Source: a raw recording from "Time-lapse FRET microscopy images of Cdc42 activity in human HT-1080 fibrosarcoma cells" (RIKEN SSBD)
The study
HT-1080 cells carrying one FRET biosensor each, Raichu-Cdc42 (11 recordings) or Raichu-Rac1 (8), were replated on collagen-coated glass for about 1 hour and imaged during spontaneous random migration. The collection was made to relate local GTPase activity to edge protrusion and retraction.

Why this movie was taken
It is one of the Raichu-Cdc42 recordings, in 10% serum, with no stimulus or drug recorded. Widefield, 60x oil. Two panels show the same field at the same time. Left, grey: CFP + FRET emission, the amount of membrane-targeted sensor, not activity. Right: FRET/CFP ratio, reporting Cdc42 activity, blue (1.59) to red (1.96); brightness follows sensor intensity and very dim areas are black. Each panel is 86 µm wide, 0.329 µm per pixel. There are 121 consecutive frames; the interval is uncertain (archive 10 min, about 1 min inferred more likely), so use frame numbers. Background was subtracted and channels smoothed; bleaching was not corrected, so slow whole-cell colour drift may be technical. Fine speckle is noise, and ratios at dim edges or on debris are unreliable.

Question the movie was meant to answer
How, if at all, does local Cdc42 activity relate to movements of the cell edge?

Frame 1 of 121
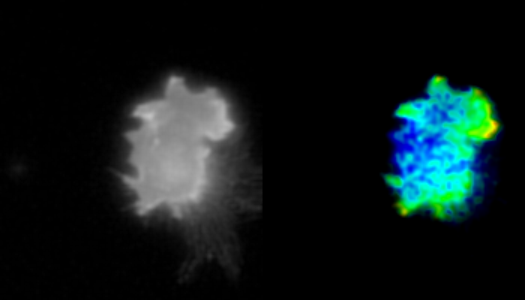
A single HT-1080 fibrosarcoma cell is crawling without a stimulus on collagen, which it grips through integrin adhesions. Cdc42 is a membrane-bound switch, turned on when GEFs load it with GTP and off by GAPs. In other work, active Cdc42 acts through N-WASP and Arp2/3, formins and PAK to build actin and steer polarity, while RhoA-driven myosin helps pull edges back. Raichu-Cdc42 gains FRET when its own Cdc42 is GTP-loaded, so it reports the local GEF/GAP balance. The recording asks whether that balance changes before, during or after the edge moves.

At this moment the cell is spread but ragged, with several short pointed projections rather than one broad lamellipodium. Cdc42 activity is already uneven: it is highest along the outer rim of one rounded lobe, raised at several projection tips, and lowest in the body and along the flank opposite that lobe. The lobe's rim is bright in sensor too, but the ratio largely corrects for sensor amount and thickness. Faint membrane strands fan out from one end and the neighbouring side; they are probably retraction fibres left as the cell withdrew, although very thin spread membrane is possible. One frame cannot show whether the active lobe is advancing, so its next movement is the first test.

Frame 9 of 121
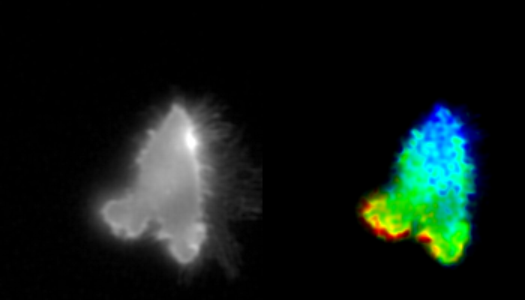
The cell reverses its polarity, shutting down the active lobe noted earlier and building a new front with two lobes at the opposite end. That old lobe advances about 3 µm through frame 3, then stalls. Its Cdc42 activity fades by frame 4 and is low by frames 5–6, when the lobe has drawn back only 1–3 µm; it collapses by frame 8. Here, then, the edge stops advancing first, activity falls next and most of the retraction follows, though that order does not prove cause. Sensor brightens at the collapsing lobe's base, and by frames 6–7 the ratio there is low, probably from membrane folding or thickening. The fresh fringe of strands beside it supports the retraction-fibre reading.

At the new front, one lobe grows from a small tip already active at frame 2. The other swells from a thin process into a broad lobe between frames 5 and 8, its rim becoming the most active site. GEFs are probably concentrating there as actin assembly pushes outward, but protrusion and activation rise too closely together to order. The opposite changes at the two ends rule out bleaching.

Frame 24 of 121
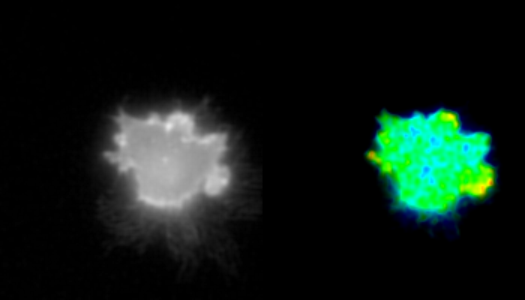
The cell reverses polarity again, then begins breaking up the resulting front. Its two lobes first merge into a broad edge, still strongly active at frame 11. Its advance slows to a standstill by frames 11–13 while Cdc42 activity falls, and by frame 14 activity is low although the lobe remains extended; it withdraws over frames 17–21, leaving fresh retraction fibres. Activity loss again comes after the edge stalls but before most of the retraction.

The opposite end is a low-activity tail that shortens and rounds until frame 13. Its edge turns around and its rim activates in the same one or two frames, 13–14, too closely to say which leads. Activity then climbs further as the edge advances more than 10 µm, forming two active corners by frames 19–21, so the strongest activation accompanies protrusion already under way. GAPs probably dominate at the old front while GEFs activate Cdc42 at the recovering tail.

By frame 24 the newest rear has pulled in and the front-to-rear gradient has flattened. Activity persists in small projections, chiefly a rounded side lobe, so several sites may be competing to become the next front.

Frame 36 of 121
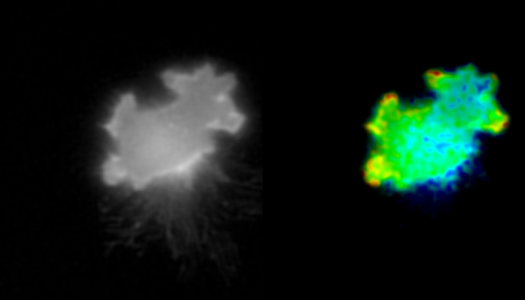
The cell settles one competition between fronts and starts another. The rounded side lobe, the strongest site at frame 24, loses: by frame 28 Cdc42 activity has fallen except at its tip as it narrows to a spike, which becomes a low-activity tail and is gone by frame 32, leaving fibres. Here inactivation accompanies narrowing but precedes the final withdrawal. So high activity does not guarantee a lasting protrusion.

A smaller active bump wins, extending from frame 28 and broadening into a thin fan by frames 34–36. Activity stays at its corners while its interior and much of its advancing edge are low, so protrusion there does not need uniformly high Cdc42 activity; Rac-driven Arp2/3 assembly may carry it.

On the opposite flank, one corner begins to advance at frame 33 and activates over the same frames, strongly by frames 34–35, as it moves out about 6 µm and swells into a lobe by frame 36; neither change clearly leads. The fibre-bearing rear between these fronts has low activity and pulls inward beneath the growing fan, probably under myosin tension.

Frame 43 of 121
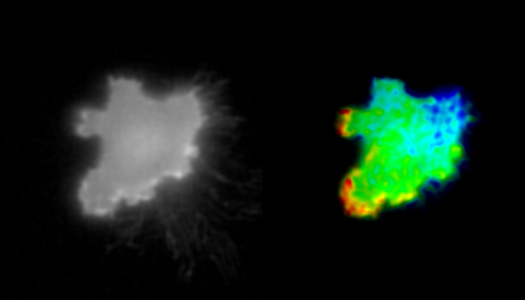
The cell abandons the fan and shifts its front to the opposite flank. Cdc42 shuts off in the fan's interior by frames 38–39 while it is still extended, and its active corners follow by frame 41. The fan is then narrowing, and it has collapsed by frame 43, leaving fresh fibres. This is another retraction preceded by activity loss, probably GAP-dominated signalling before myosin pulls the edge in. My earlier suggestion that Rac carried the fan needs tempering, because its low interior may already have marked a failing front.

On the new front, the uppermost lobe widens with a very active tip at frames 37–38, then loses activity by frames 42–43 while still extended, which makes it a test case for whether withdrawal follows. A small neighbouring spike becomes an active knob. The corner lobe dips in activity, then regains it by frame 41 and keeps advancing. By frame 43 activity spreads from it along the former fibre-bearing rear, now scalloped with small bumps, so that rear is probably being re-recruited for protrusion.

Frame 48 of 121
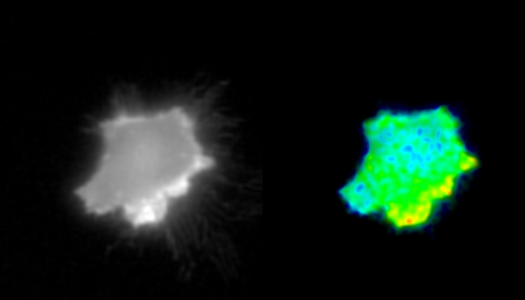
The cell moves its front again, from the flank bearing the knob and corner lobe to its former fibre-bearing rear. The test case set at frame 43 is met: the uppermost lobe, already low in Cdc42 activity, draws back slowly through frames 44–47 and is gone by frame 48, leaving fresh fibres. The knob follows faster, its activity falling sharply at frame 44 just as its tip begins to pull back, before it thins to a spike and is absorbed. In both, activity is lost early, with most of the retraction still to come and myosin probably doing the pulling.

The former rear is indeed re-recruited. Its rim was modestly active at frame 43 and creeps outward by about 1 µm, then activity jumps at frame 45 as it pushes active lobes over the old fibres, so strong activation arrives with the advance rather than clearly before it. Sensor is bright there too, probably from ruffled, thicker membrane.

The corner lobe loses activity from frame 46 and is low by frame 48 while still extended, making it the next test. Activity partly recovers along the old fan side without clear protrusion, so modest activation alone seems insufficient.

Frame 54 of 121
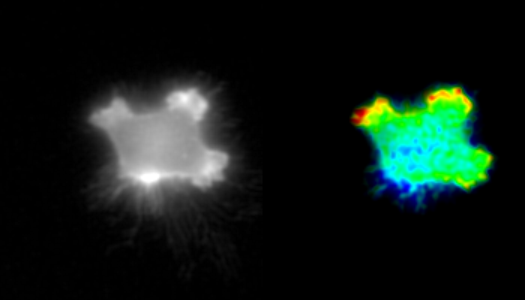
The cell reverses again, dropping its front on the re-recruited rear and pushing out three separate lobes elsewhere. The corner lobe passes its test: already low in Cdc42 activity, it thins to a spike by frame 50 and is gone by frame 51. The neighbouring rear lobe loses activity over frames 49–50 while still extended, then collapses by frame 52, exposing fibres. Its base stays low in activity but bright in sensor, probably from membrane bunched up as myosin contracts.

The new lobes start differently. One corner opposite the failed front shows active spots at frames 51–52 and extends clearly only at frames 53–54, so activation comes first. The other begins extending at frame 50 with little activity and becomes strongly active by frame 53, so strong activation is not always needed to start protrusion; it may reinforce it. The side lobe grows from the already active tip seen at frame 48, but by frame 54 its activity is mostly confined to the rim, so it may be weakening.

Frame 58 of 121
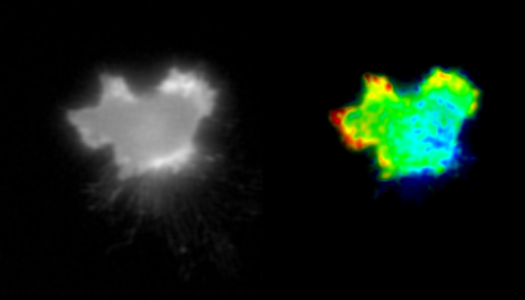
The cell settles its three-way competition by dropping the side lobe and rotating its polarity toward the most active corner. The side lobe was indeed weakening: it narrows by frame 55 with only its tip still active, loses Cdc42 activity over frames 56–57 while still extended as a spike, and is gone by frame 58. Narrowing and inactivation overlap here, but low activity precedes final withdrawal. Sensor stays bright along the contracting rear, probably as myosin gathers membrane there.

The winning corner extends and then widens, its activity concentrating in a rim over frames 57–58, and the neighbouring bump lengthens into an active lobe. A small active bump also appears at the adjacent end of the old rear, activating and protruding together. The body's low-activity zone shifts toward the failed lobe, so GEF/GAP balance is probably retuned beyond the edge itself. The third lobe briefly sends out a highly active spike at frame 56, then rounds and dims by frame 58 while still extended: the next test.

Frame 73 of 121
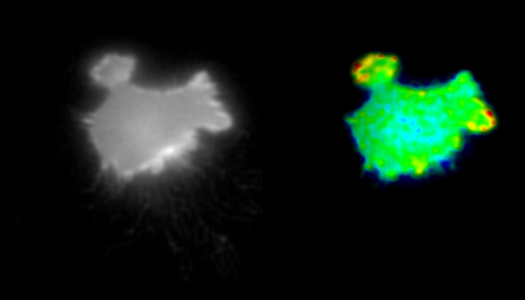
The cell fails to hold the polarity it seemed to choose: the "winning" corner was only a temporary leader. That corner stops advancing at frame 61 while its tip is still active, drops to low Cdc42 activity as a spike by frame 63, and is gone by frame 68. The third lobe passes its test, falling to its lowest activity over frames 61–62 after drawing back only a few micrometres, then pulling in by frame 63.

The small bump at the end of the old rear leads next, strongly active over frames 60–67 as it extends. It turns low abruptly at frame 68, just as its advance ends and while it is still extended, and has withdrawn by frame 73. The opposite end of that rear activates as it moves outward from frame 64, spikes by frame 68, then retracts.

Two lobes now dominate. One regrows from a tiny, modestly active tip at frames 64–66 where the neighbouring bump had shrunk, swelling from frame 67, so sites can be reused, probably through renewed GEF recruitment. The other starts outward at frame 66 with little activity and becomes strongly active by frames 67–68 as it swells; its upper point has since dimmed while extended, the next test.

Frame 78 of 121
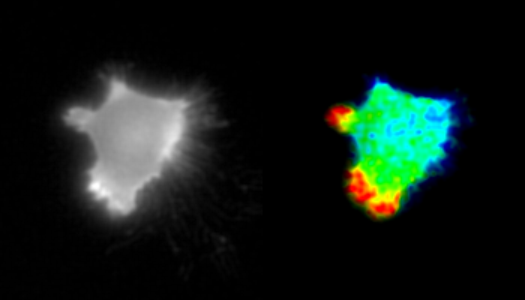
The cell reverses its polarity again, shutting down both dominant lobes before building a front on the opposite side. The test at the dimmed upper point is met: it flattens into the edge by frame 75. The rest of that lobe loses most of its Cdc42 activity at frame 74, is lowest at frame 76 while still extended, and collapses over frames 77–78 into a fresh fan of retraction fibres. The regrown lobe dims over the same frames, shrinks at frame 77 and by frame 78 is reduced to a short, low-activity stub.

At the new front, one corner pokes outward slightly at frame 74 with little activity, then activates strongly from frame 75 as it advances and broadens, which fits reinforcement better than initiation. A nearby low-activity spike instead gains an active tip by frame 75 and swells into a knob later. Because both old lobes fade before the new sites peak, the fronts may be competing for a limited pool of GEFs or other activators. Myosin probably draws in the new rear, where bright sensor suggests bunched membrane.

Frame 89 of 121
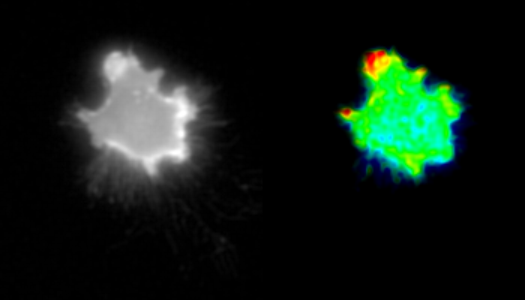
The cell reverses once more, giving up the corner and knob built by frame 78 and re-recruiting its fibre-bearing rear and a neighbouring point. The corner front loses Cdc42 activity over frames 82–83 after its advance has stopped but while still extended, then collapses by frame 85 into fresh retraction fibres. The knob first widens into a two-pointed lobe, weakens at frame 83, is low yet extended at frames 84–85, and has shrunk to a spike by frame 87. Both are again inactivated before most of their withdrawal.

The old rear stops retracting at frame 81 and creeps outward from frame 82 as its rim activates, swelling into a lobe by frame 85; movement and activation start too closely to order. The point is the low-activity stub left by the earlier regrown lobe, so that site is used yet again; its tip activates as it lengthens over frames 82–83, then broadens into the leading lobe. New activity rises while the knob is still active, so competition for activators, if real, allows overlap.

By frame 89 the rear-derived lobe has dimmed while extended, the next test. The knob's remnant has an active tip, perhaps a site for reuse, though its ratio is less certain at that thin edge.

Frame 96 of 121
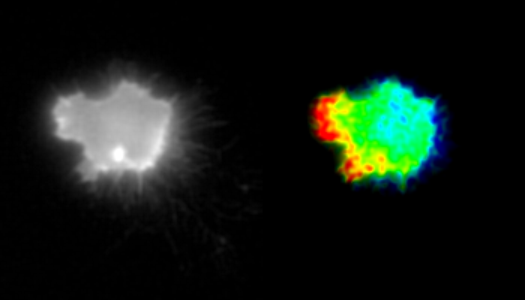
The cell reverses again: it shuts down the leading lobe and makes a front from the knob's remnant, resolving many sites into one clear front-to-rear gradient. The remnant's active tip was real and the site is reused: it swells through frames 90–91 into a broad lobe by frame 93, with Cdc42 activity concentrated in its rim. Activation was there before the broadening, probably through local GEF recruitment.

The leading lobe dims at frame 90, has lost most of its activity at frame 91 while still extended, and is pulling back by frame 93, leaving a faint fringe of fibres. The rear-derived lobe meets its test too, flattening over frames 90–93 into a smooth, low-activity rear.

Next to the new front, the fibre-bearing corner gains activity over frames 91–92 before its edge moves, then advances from frame 93 and intensifies at frames 95–96 as it pushes out, so modest activation leads here and stronger activity follows the advance. A compact sensor-rich spot lies behind this corner by frame 96, within a locally active patch; it is probably folded membrane or a macropinocytic ruffle, and the raised ratio suggests active Cdc42 there too.

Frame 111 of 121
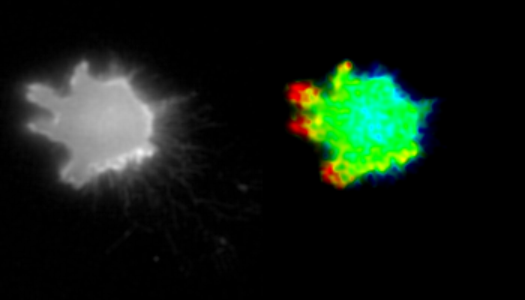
The cell reverses its polarity twice more, ending with its front on roughly the side where it began. The broad front of frame 96 stops advancing and loses most of its Cdc42 activity over frames 97–99 while its edge holds almost still, so inactivation here comes well before any withdrawal. Its neighbouring corner is active through frame 102, weaker but still extended at frame 103, and flattened by frame 106.

Meanwhile two bumps on the opposite side, already active at frame 101, swell into lobes by frame 103. They sharpen and dim by frame 106, are low yet still largely extended at frame 109, and have withdrawn by frame 111, again inactivated before most of the retraction. A separate spike lengthens over frames 98–100 with a strongly active tip; its activity drops at frame 101 as lengthening stops, and it then shrinks, so elongation and activity end together.

The old front side reactivates from frame 107, and two of its bumps lengthen into fingers by frames 110–111, while the failed corner is reused. A third has narrowed to a spike active only at its tip: the next test. The rear's rim also gains modest activity, without clear protrusion yet.

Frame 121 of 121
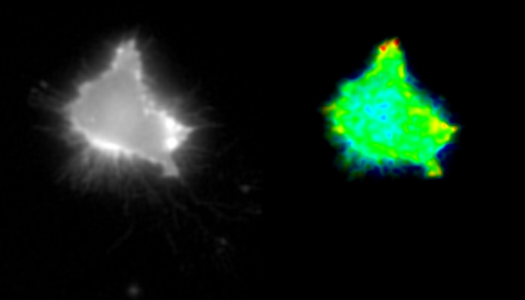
The cell reverses once more, abandoning the front it had just rebuilt and ending with a leading lobe on another flank. The spike test is met: its tip is low in Cdc42 activity by frame 113 while still extended, and it is gone by frame 118. The two fingers and the reused corner follow. The larger finger swells into a knob, dims at frame 114 once its advance has stopped, is low yet extended at frames 115–116 and has withdrawn by frame 118, leaving fibres. The corner behaves similarly; the sensor-bright rim that forms there, with only cell-average activity, probably marks membrane gathered by myosin.

The modestly active rear rim sprouts small points from frame 113. Most of it then quiets, but the end next to the new lobe keeps advancing, roughly 8 µm by frame 121, as a ruffled, sensor-rich corner that stays moderately active: a second, weaker front. The new lobe pokes out at frame 114 with modest activity, intensifies by frame 115 as it lengthens, then broadens at its base, which suggests reinforcement.

Across the movie, Cdc42 activity follows edge velocity by about one frame: edges usually stall before activity falls, yet activity is mostly lost before the bulk of the retraction. These correlations cannot prove causation.

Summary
This HT-1080 cell crawls by repeatedly building and abandoning short-lived fronts. Cdc42 is switched on locally where GEFs outweigh GAPs and probably supports actin assembly at those sites; myosin probably pulls failed edges in, leaving adhesive retraction fibres. In frame 1, activity is highest at one lobe. That lobe inactivates by frames 5–6 and collapses by frame 8 as a two-lobed front forms opposite. This front fails over frames 14–21. A fan then grows by frame 36 and collapses by frame 43, and the former rear is re-recruited by frames 45–48 but fails by frame 52. A three-way competition briefly favours one corner at frame 58, yet it is gone by frame 68. Further fronts fail around frames 77–78, 85, 93, 97–106 and 113–118, and the movie ends with a new lobe, active at its tip, and a weaker active corner advancing beside it. Despite these reversals the cell shifts roughly 20 µm from its starting position, away from its oldest fibres.

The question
This movie answers it partly. Local Cdc42 activity tracks edge velocity closely (correlation about 0.6–0.7), but with a delay of about one frame: the edge changes first. Three other Cdc42 cells of the set show the same direction, with delays of about 0.5–1.5 frames, and earlier HT-1080 work with a Raichu-Cdc42 probe also found edge change preceding activity [PMC2573959]. In most large retractions the edge stops advancing before activity has halved, yet activity has halved when only about a tenth of the withdrawal is done. Hence lobes were low yet still largely extended at frames 5–6, 38–39, 48, 61, 76, 85, 109 and 116, then collapsed. Protrusion starts vary: activation led at some sites (51–54, 91–94), movement led at others (49–51, 73–75, 113–115), and many were too close to order (5–8, 13–14, 33–36, 82–85). Modest activity also appeared without protrusion (48). Activity therefore seems to reinforce and sustain protrusions rather than simply trigger them, and its loss marks a stalled edge about to withdraw. The uncertain frame interval, unreliable thin edges and lack of perturbation leave delays in minutes and causation unresolved. Slow whole-cell ratio drift may be technical; the local contrasts are sounder.

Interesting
Protrusion sites are reused. Small tips or stubs left by collapsed lobes regrew at frames 65–73, 82–88 and 89–93, the first two at nearly the same place. Remaining adhesions or GEFs could act as a short-term memory. I am moderately sure of the reuse, not of the mechanism; imaging paxillin or a tagged GEF with the sensor, and comparing regrowth with chance, would test it.

Sensor-rich membrane at the edge comes in two kinds. Ruffling fronts are bright and active (frames 48, 58, 121), and this is the commoner case; some contracting edges are bright with activity at or below the cell average (frames 6, 85, 118). Membrane probably folds in both, so sensor brightness alone does not report activity, although selective sensor accumulation is possible. A neutral membrane marker, a myosin reporter and blebbistatin would separate these ideas.

Some retraction fibres persist and carry bright spots, at similar positions in frames 89 and 121. They could be membrane beads or migrasomes, and old fibres might guide later protrusions. I have low confidence in their identity, since debris is possible; TSPAN4 labelling and electron microscopy would test it, and cutting fibres by laser would test guidance.

